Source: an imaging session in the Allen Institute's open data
# One visual cortex neuron, and the synapses that stir before it fires

One synapse on the neuron described here raised its glutamate signal ninefold when stripes drifted the right way, and overall it followed movies more faithfully than any other. Yet in the tenth of a second before the neuron fired, this synapse was doing nothing unusual. The best warning, and it was a weak one, came from a few other synapses, unremarkable as visual detectors. Three of those had partners tens of micrometres away that tended to burst when they did, even in front of a blank screen.

Most of the sampled inputs were nearly independent of one another. A few formed small groups, scattered over the dendrites, that rose and fell together and responded differently to running. That picture rests on one neuron in one mouse, and on 29 of its thousands of synapses.

## The cell and the experiment

Excitatory neurons in layer 2/3 of primary visual cortex collect glutamate from layer 4, from their neighbours and from more distant brain areas. They weigh it against inhibition and pass a sparse stream of spikes to other cortical cells. Most recordings show only the outcome. Here both sides were visible at once.

The cell body lay 176 µm deep in the primary visual cortex of a four-month-old male mouse. Its depth and spiny dendrites suggest a layer 2/3 pyramidal cell. It carried a red calcium sensor, RCaMP3, whose flashes in the cell body stand in for spikes. It also carried a green glutamate sensor, iGluSnFR4f, which other work has shown can detect single vesicles in the living brain (Nature Methods, 2025; PMC12904790). Glutamate shows what arrives at a synapse. It does not show how strongly the cell responds to it.

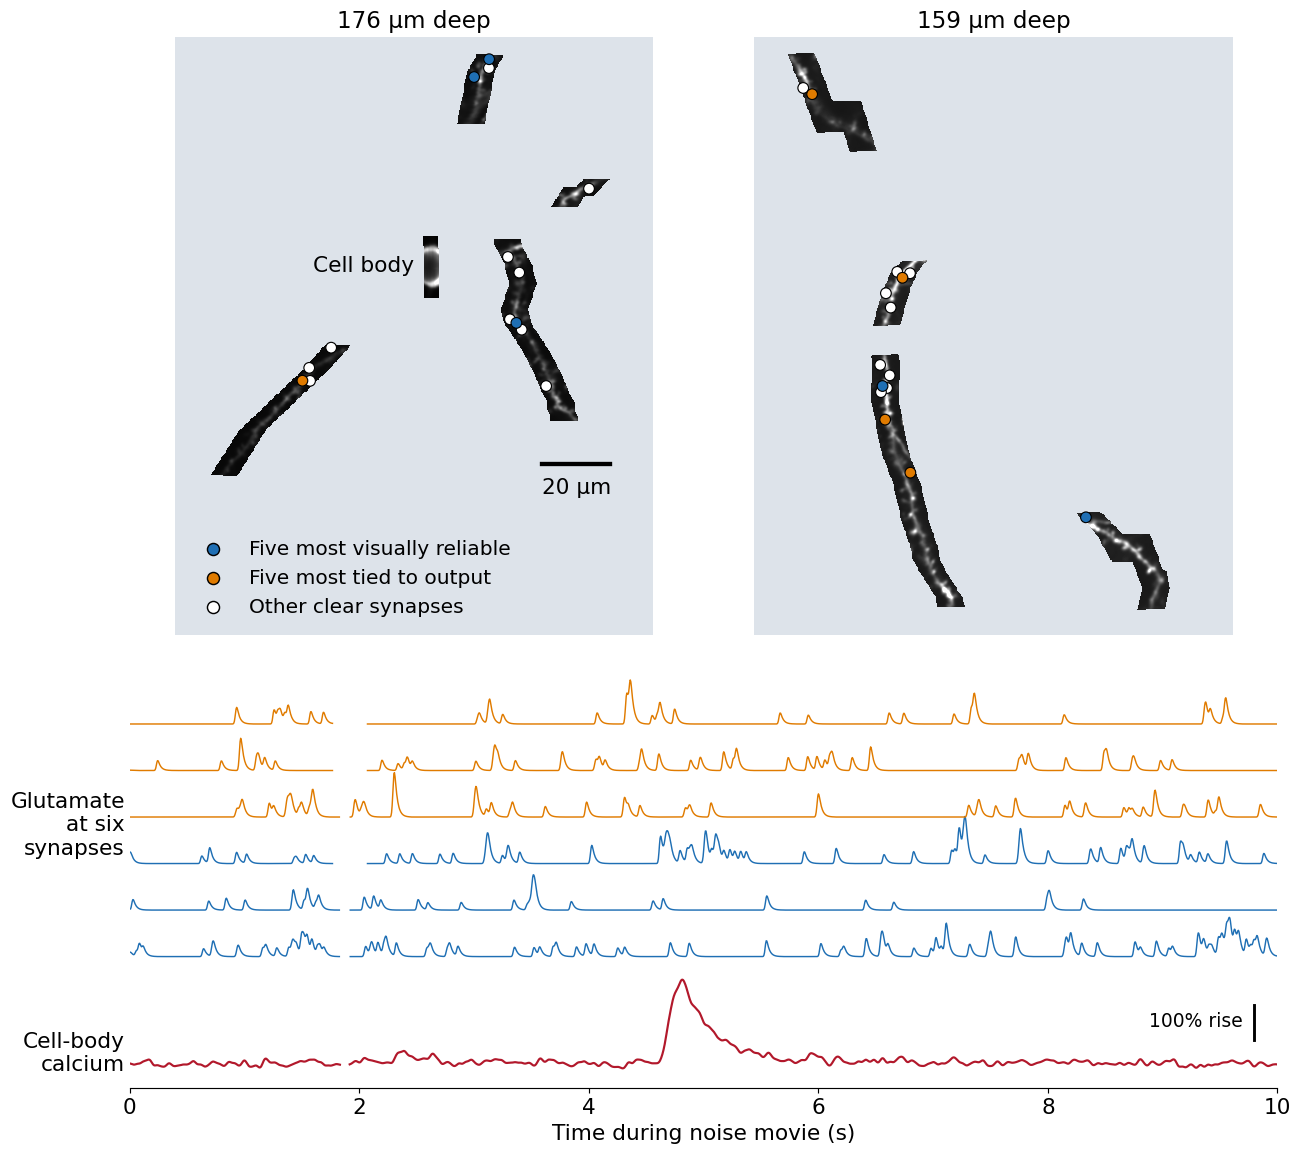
A two-photon microscope sampled the cell body and eight strips of dendrite in two planes, roughly 100 to 200 times a second, for 65 minutes. Its live motion correction went off partway through, and the shallower plane lacks about ten minutes. The experimenters assigned all eight strips to this cell, and five clearly echoed its larger calcium events. The figure shows the strips and ten seconds of activity, with the glutamate traces denoised. Of 59 candidate release sites, 29 gave clear, distinct signals, and these are the synapses discussed below. Another 29 were too faint to trust, and one appeared to duplicate its neighbour.

The mouse had no task and was free to run on a wheel, which it did 38% of the time. It saw drifting gratings in eight directions, twenty times each. It also saw three film clips, shuffled versions of those clips, and a five-minute "zebra" noise movie, five times each. Synaptic responses to the five noise showings lined up within 7 ms, so the stimulus timing is sound. No pupil or eye measurements were available.

## Steady input, rare output

The cell body produced 579 calcium events in 63 usable minutes, about nine a minute. Noise would account for about six of the 579. The median event raised fluorescence by 36%, but 41 events more than doubled it and the largest reached 287%. These large events were probably bursts of spikes, and single spikes may have gone unseen. The calcium signal stood above the event threshold only 4% of the time.

The synapses were far busier, with a median of roughly six detected glutamate transients per second. That count includes noise and is not a true release rate. Their pooled signal changed little with the stimulus. Compared with a grey screen, it was 8% higher during gratings, 7% higher during film and 15% higher during the noise movie. The cell body went from 3.7 events a minute on grey to 9.7, 6.8 and 12.7. The grey rate is rough, resting on about 15 events in four minutes of short gaps and blank trials. With the mouse standing still, the noise movie raised input by 12% and doubled output, while gratings and film barely changed the input.

A spike threshold is the likely reason: a cell held below threshold can turn a small rise in drive into a large rise in firing. The contrast is probably exaggerated here, because the glutamate measure has a noise floor and discards slow changes.

## Output comes with a brief swell that mostly does not repeat

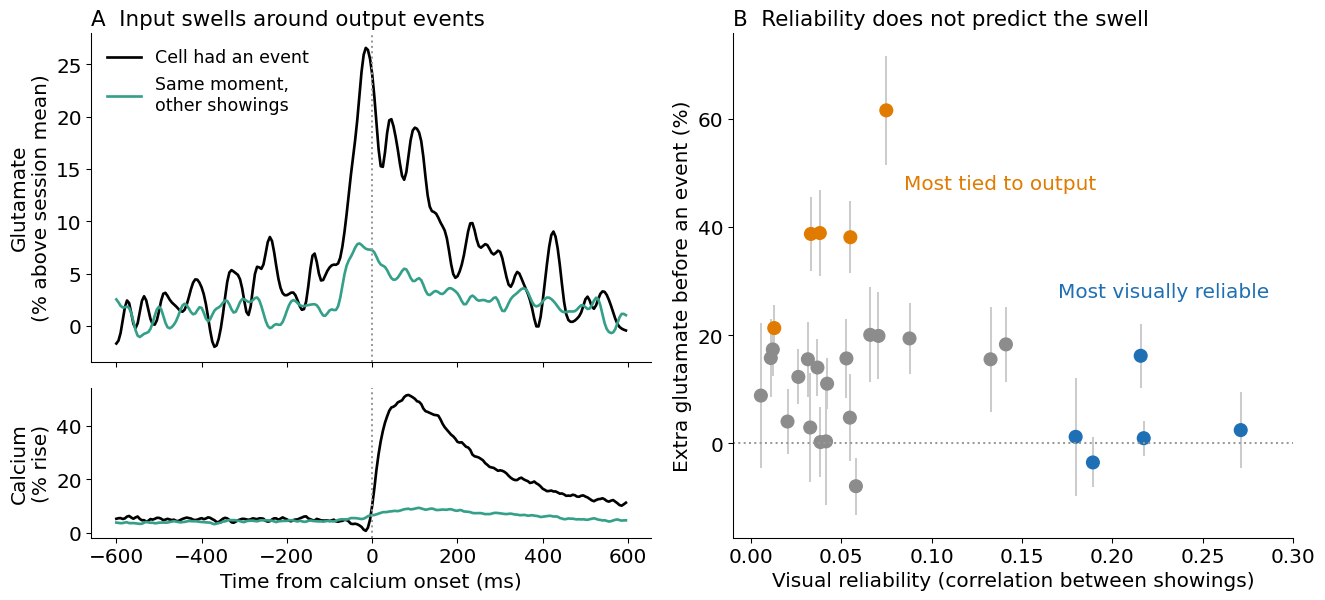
In the 100 ms before a calcium event, pooled glutamate was 13% higher than at nearby times, where chance would give about ±2%. The swell was brief. It was absent 200 to 500 ms beforehand, peaked about 15 ms before calcium began to climb, and stayed high for another 100 ms before fading (panel A). Calcium lags spikes, so the peak need not precede the first spike. The swell was widely shared, with 27 of the 29 synapses leaning upward and ten doing so significantly.

The movie explained only a small part of it. At the same moments in the other four showings, glutamate was up by just 4%. About 70% of the swell therefore belonged to that particular showing. The output was similarly fickle. An event during the noise movie recurred within 150 ms on another showing 17% of the time, against 6% by chance.

Running does not account for the swell, which measured 15% when the mouse was still and 10% when it ran. Nor does red calcium light leaking into the green signal. The swell was already present 30 to 100 ms before calcium rose, and the cell body's own green signal was flat before events.

The sampled synapses were nevertheless weak predictors. Given a moment before an event and an ordinary moment, their combined activity picked the right one 62% of the time in held-out data, where guessing gives 50%. They also said nothing about how large the event would be (rank correlation 0.05).

So few synapses are unlikely to fire the cell themselves. More probably they are a sample of a much larger wave of shared activity, while unseen synapses, inhibition and the dendrites settle the size of the response. Some of that wave may still be visual, since a shift of gaze makes the same movie frame a different image on the retina.

## The most reliable synapses are not the best heralds

Synapses differed in how closely they were tied to output (panel B, where the bars show chance variation). The five most tightly linked rose by 21% to 62% before events. This was not just lucky selection. The top five picked from alternate minutes of the session rose by 31% and 22% in the minutes left out, against 11% and 9% for the remaining synapses. Even so, none of the five alone picked out the moment before an event more than 56% of the time.

These heralds were ordinary visual reporters at best. Their reliability, meaning the correlation between two showings of the same movie, was 0.01 to 0.08. None had a significant grating preference. The five most reliable synapses scored 0.18 to 0.27, yet together they rose by only 3% before events, within chance, although one of them did rise by 16%. Across all 29, reliability and the link to output were unrelated (rank correlation −0.14, p = 0.47). Brightness did not predict the link either.

Other work shows that cortical neurons with similar visual responses connect preferentially, and more often through several synapses (PMC10054929). This session does not contradict that rule, because a synapse can be reliable about a feature that the cell ignores. It does show that, in this cell, a strong visual response is a poor guide to which input is active when the cell fires. My guess is that the heralds come from nearby cortical cells that belong to the same active group as this neuron. They could be fellow passengers in that group as easily as drivers.

## A synapse's closest partner can be far away

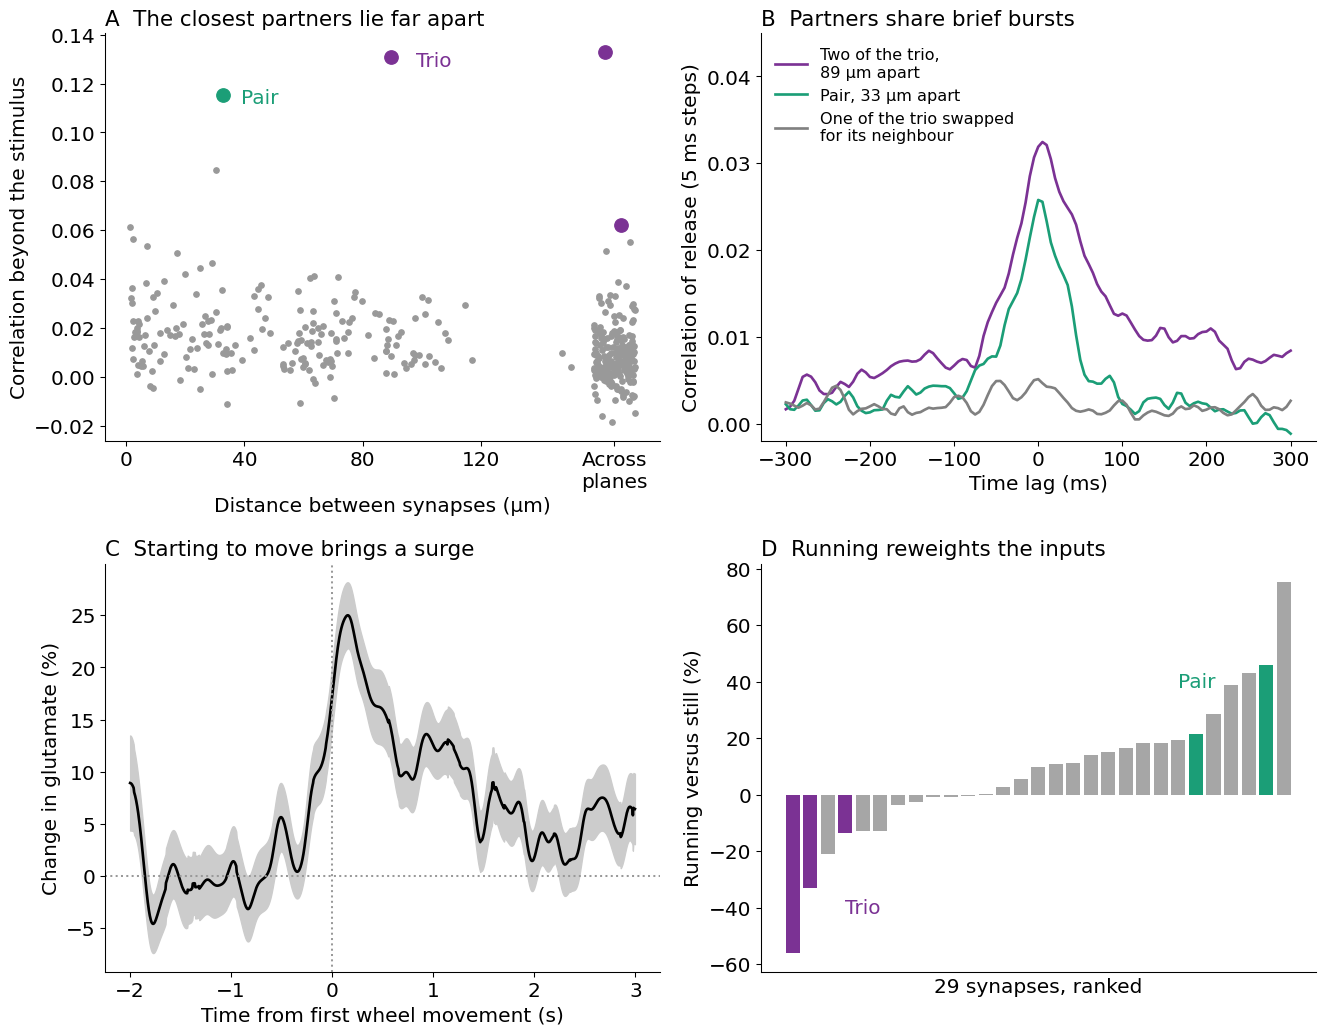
Most synapses were nearly independent of one another. With the repeatable response to the movies set aside, the median correlation among the 406 pairs was 0.01. A few pairs stood well clear of the rest, and they were not neighbours (panel A).

Three synapses on separate strips of dendrite formed a trio. One member correlated at 0.13 with each of the other two, one 89 µm away and one in the other plane. Those two correlated with each other at 0.06. A separate pair, 33 µm apart, reached 0.12. Even these values are small, as expected when release is probabilistic and the measurement noisy. But the partners also liked the same movie moments. Their repeatable responses correlated at 0.65 to 0.75 after allowing for noise, against 0.02 for a typical pair. Two members of the trio and one of the pair were among the five heralds.

The partnerships did not need a stimulus. The three strongest links were at least as strong, or very nearly so, on a grey screen as overall, and they held in both halves of the session. Tissue motion or a general glow of glutamate should affect neighbouring sites alike. Yet replacing a trio member with a synapse only 2 to 3 µm from it cut the correlation to below 0.03. Panel B shows this in finer time steps, which make all the values smaller. One synapse seen in both planes cannot explain links between distant sites in a single plane.

Closeness itself counted for little. Synapses within 10 µm of each other had a median correlation of about 0.02, against 0.015 for more distant ones in the same plane. The small excess came from sites within 3 µm, whose light may overlap. Nor were the movie responses of neighbours clearly more alike than those of distant synapses.

There are two natural explanations for distant partners. One axon may contact the cell in several places, or separate presynaptic cells may fire together. The strongest shared bursts were 65 to 90 ms wide and lacked the needle-sharp coincidence expected from the same spikes reaching two terminals. For the trio I therefore favour separate cells. The pair shared nearly all of its burst structure and is the better candidate for a single axon. Only anatomy could decide.

## Running changes the mix more than the total

When the mouse began to move after a pause, which happened 134 times, pooled glutamate rose by 21% over the first half second (panel C). The rise was already under way as the wheel began to turn and had mostly faded within two seconds. It appeared with every kind of stimulus. The faint sites showed no rise, and the cell body's green brightness changed by less than 1% over that half second. The red signal at the synapses did rise, which could mean local calcium entry or some tissue motion. The cell's event rate doubled briefly, but events were too few to be sure (p = 0.05).

Sustained running raised the pooled signal by only about 5% compared with stillness in the same stimulus showing. That small total hid large opposing changes (panel D). Fifteen synapses rose significantly, by up to 75%, and six fell, by up to 56%. Each synapse kept its habit from early to late in the session (correlation 0.91).

Partners moved together during sustained running. All three members of the trio fell, by 14%, 33% and 56%, and their two strong links weakened from about 0.13 to 0.09. At the start of a movement, however, two of them rose while the third fell. Both members of the pair rose with running, by 21% and 46%, and stayed linked. The most suppressed synapse sat about 2 µm from two others that each rose by about 15%.

The cell body did not show the boost with running that is often reported in mouse visual cortex. It had 6.6 events a minute during running and 10.7 during stillness. However, the mouse mostly stood still for the noise movie, the most effective stimulus, and within single showings the difference vanished.

Running is known to recruit several classes of inhibitory neuron in visual cortex (PMC5030095), which could absorb a small gain in excitation. The opposing synaptic changes suggest that running alters which presynaptic cells this neuron hears from. One rival remains. Resting brightness at the synapses shifted by up to 12% with running, generally in the same direction as their activity. Sustained release would do that, but so would a slight change of focus, so the exact sizes deserve caution.

## Grating-tuned inputs disagree, and half side with the cell

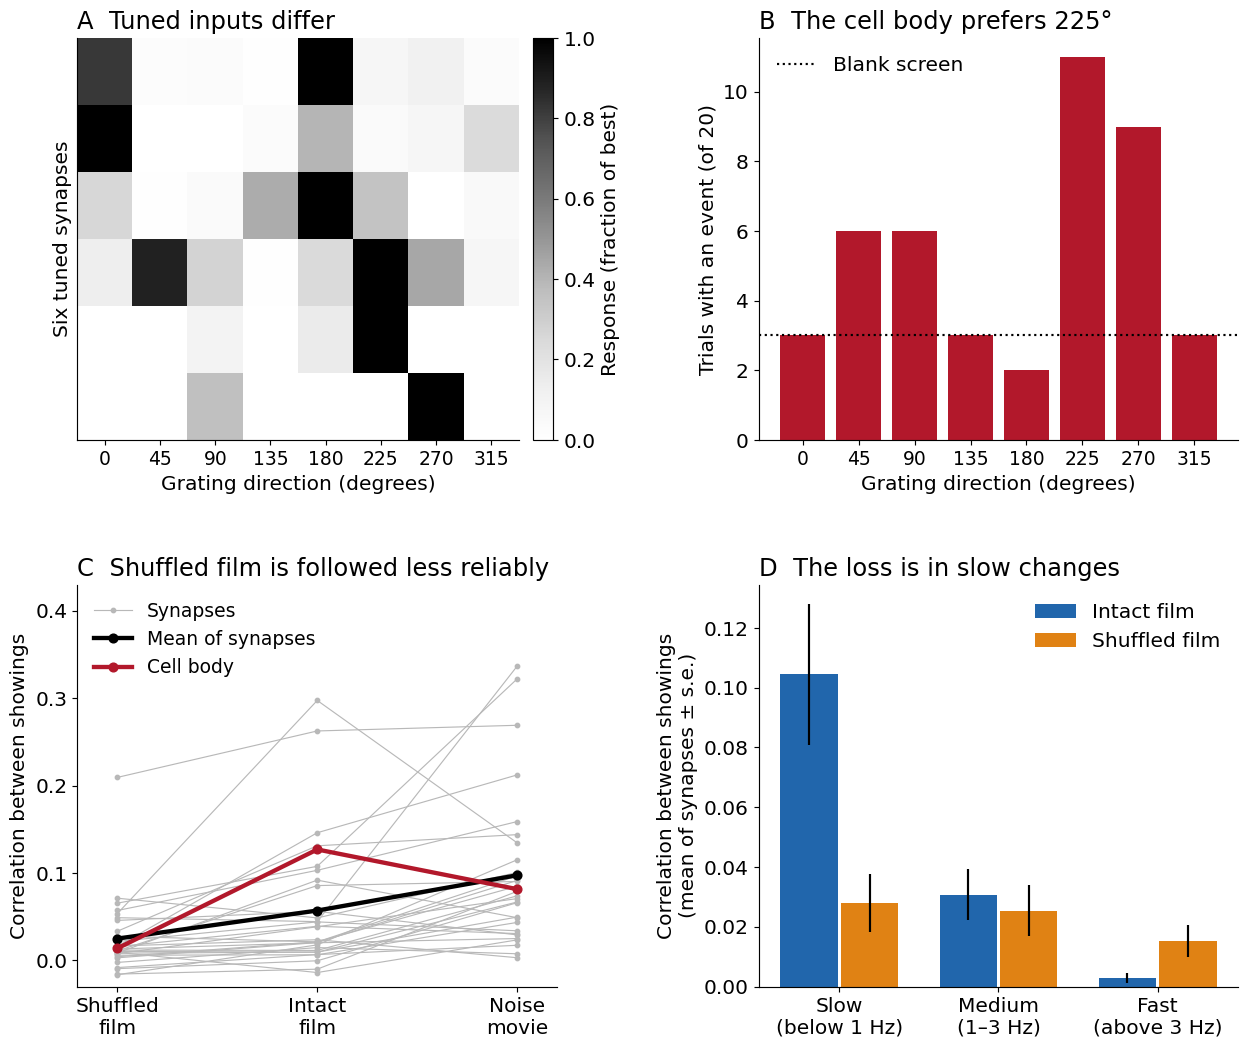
The cell body preferred gratings drifting at 225° (panel B). It produced an event on 11 of 20 such trials, on 9 of 20 at the neighbouring 270°, and on 3 of 20 blank trials.

Only six synapses had a significant direction preference in their average signal (panel A). Three favoured the 0°–180° axis, which the cell ignored. Two matched the cell at 225°, and one favoured 270°, its second-best direction. Their best responses were 1.5 to 9 times their grey-screen level, and two of the strongest reached half height 100 and 130 ms after the grating appeared. The pooled input peaked at 180°, owing to the single ninefold synapse. Without it, a shallow peak of about 15% remained at the cell's own 225°. Such mixed tuning on one neuron is well documented across species (see PMC9360921).

Average signals understate what the synapses saw. Fourteen of the 29 pulsed in time with the passing stripes, twice a second, and ten of these had no significant preference in their average. This is how inputs behave when they have separate light- and dark-preferring regions, as thalamic cells and cortical simple cells do. Their pulses came at different phases and partly cancelled in the sum. A grating can thus rearrange when glutamate arrives while hardly changing how much arrives.

## Shuffled film keeps the cell firing but removes slow, repeatable swings

The noise movie revealed far more visual synapses than grating averages did, with 27 of the 29 following it repeatably. Between 20 and 25 still did so in excerpts matched to the total grating time. Fifteen followed the intact film, and nine the shuffled film.

Shuffling lowered reliability at most synapses, from a mean of 0.057 to 0.022 (panel C). The loss lay almost entirely in slow swings of glutamate, below one cycle a second, whose reliability fell from 0.10 to 0.03 (panel D). Fast fluctuations, above three cycles a second, were faint but repeated better with shuffled film than with intact film, at 0.015 against 0.003.

At the cell body, reliability fell from 0.125 to about 0.01, no better than chance. The cell fired just as often, 6.7 against 6.8 events a minute, and the mouse ran equally in the two conditions, 57% and 59% of the time. Some timing may have survived. Events coincided across showings 10 times for shuffled film, where chance gives five, and 20 times for intact film, where it gives seven. The cell's score for intact film halves without one scene, about 15 seconds into one clip, which drew its largest event of the session. One other clip gave weaker repeatable responses, and the third gave none.

The simplest explanation is that the inputs follow the pace of the picture. Assuming that the shuffle scrambled the order of frames, it replaced lasting scenes with rapid flicker. My guess is that the cell needs a sustained push to fire a burst at the same moment each time. That does not imply a special taste for natural scenes. Artificial noise drove the synapses more reliably still, at 0.098, and the cell body at 0.08.

## What stayed out of view

Two of the clear synapses followed none of the movies and had no grating preference in their average. Both were nonetheless among the ten that rose before output, both pulsed with the stripes, and both increased with running. No clear synapse was indifferent to everything.

The 29 faint sites look different, since only four followed a movie or had a grating preference. It would be wrong to call the others non-visual synapses. They were less than half as bright as the clear ones and lay in the noisiest parts of the image, and many may not be synapses at all. The clear set is in turn biased towards bright, bursty inputs.

The cell also changed over the hour. Events were equally frequent in the two halves of the session, but they became smaller. Of the 41 largest, 25 came in the first 24 minutes and only two in the last 16, although neither resting brightness nor sampled input showed a lasting decline. Adaptation, arousal or the imaging itself could be responsible. Whether other neurons have such scattered input partners, and whether those partners cause firing or only accompany it, remains open.

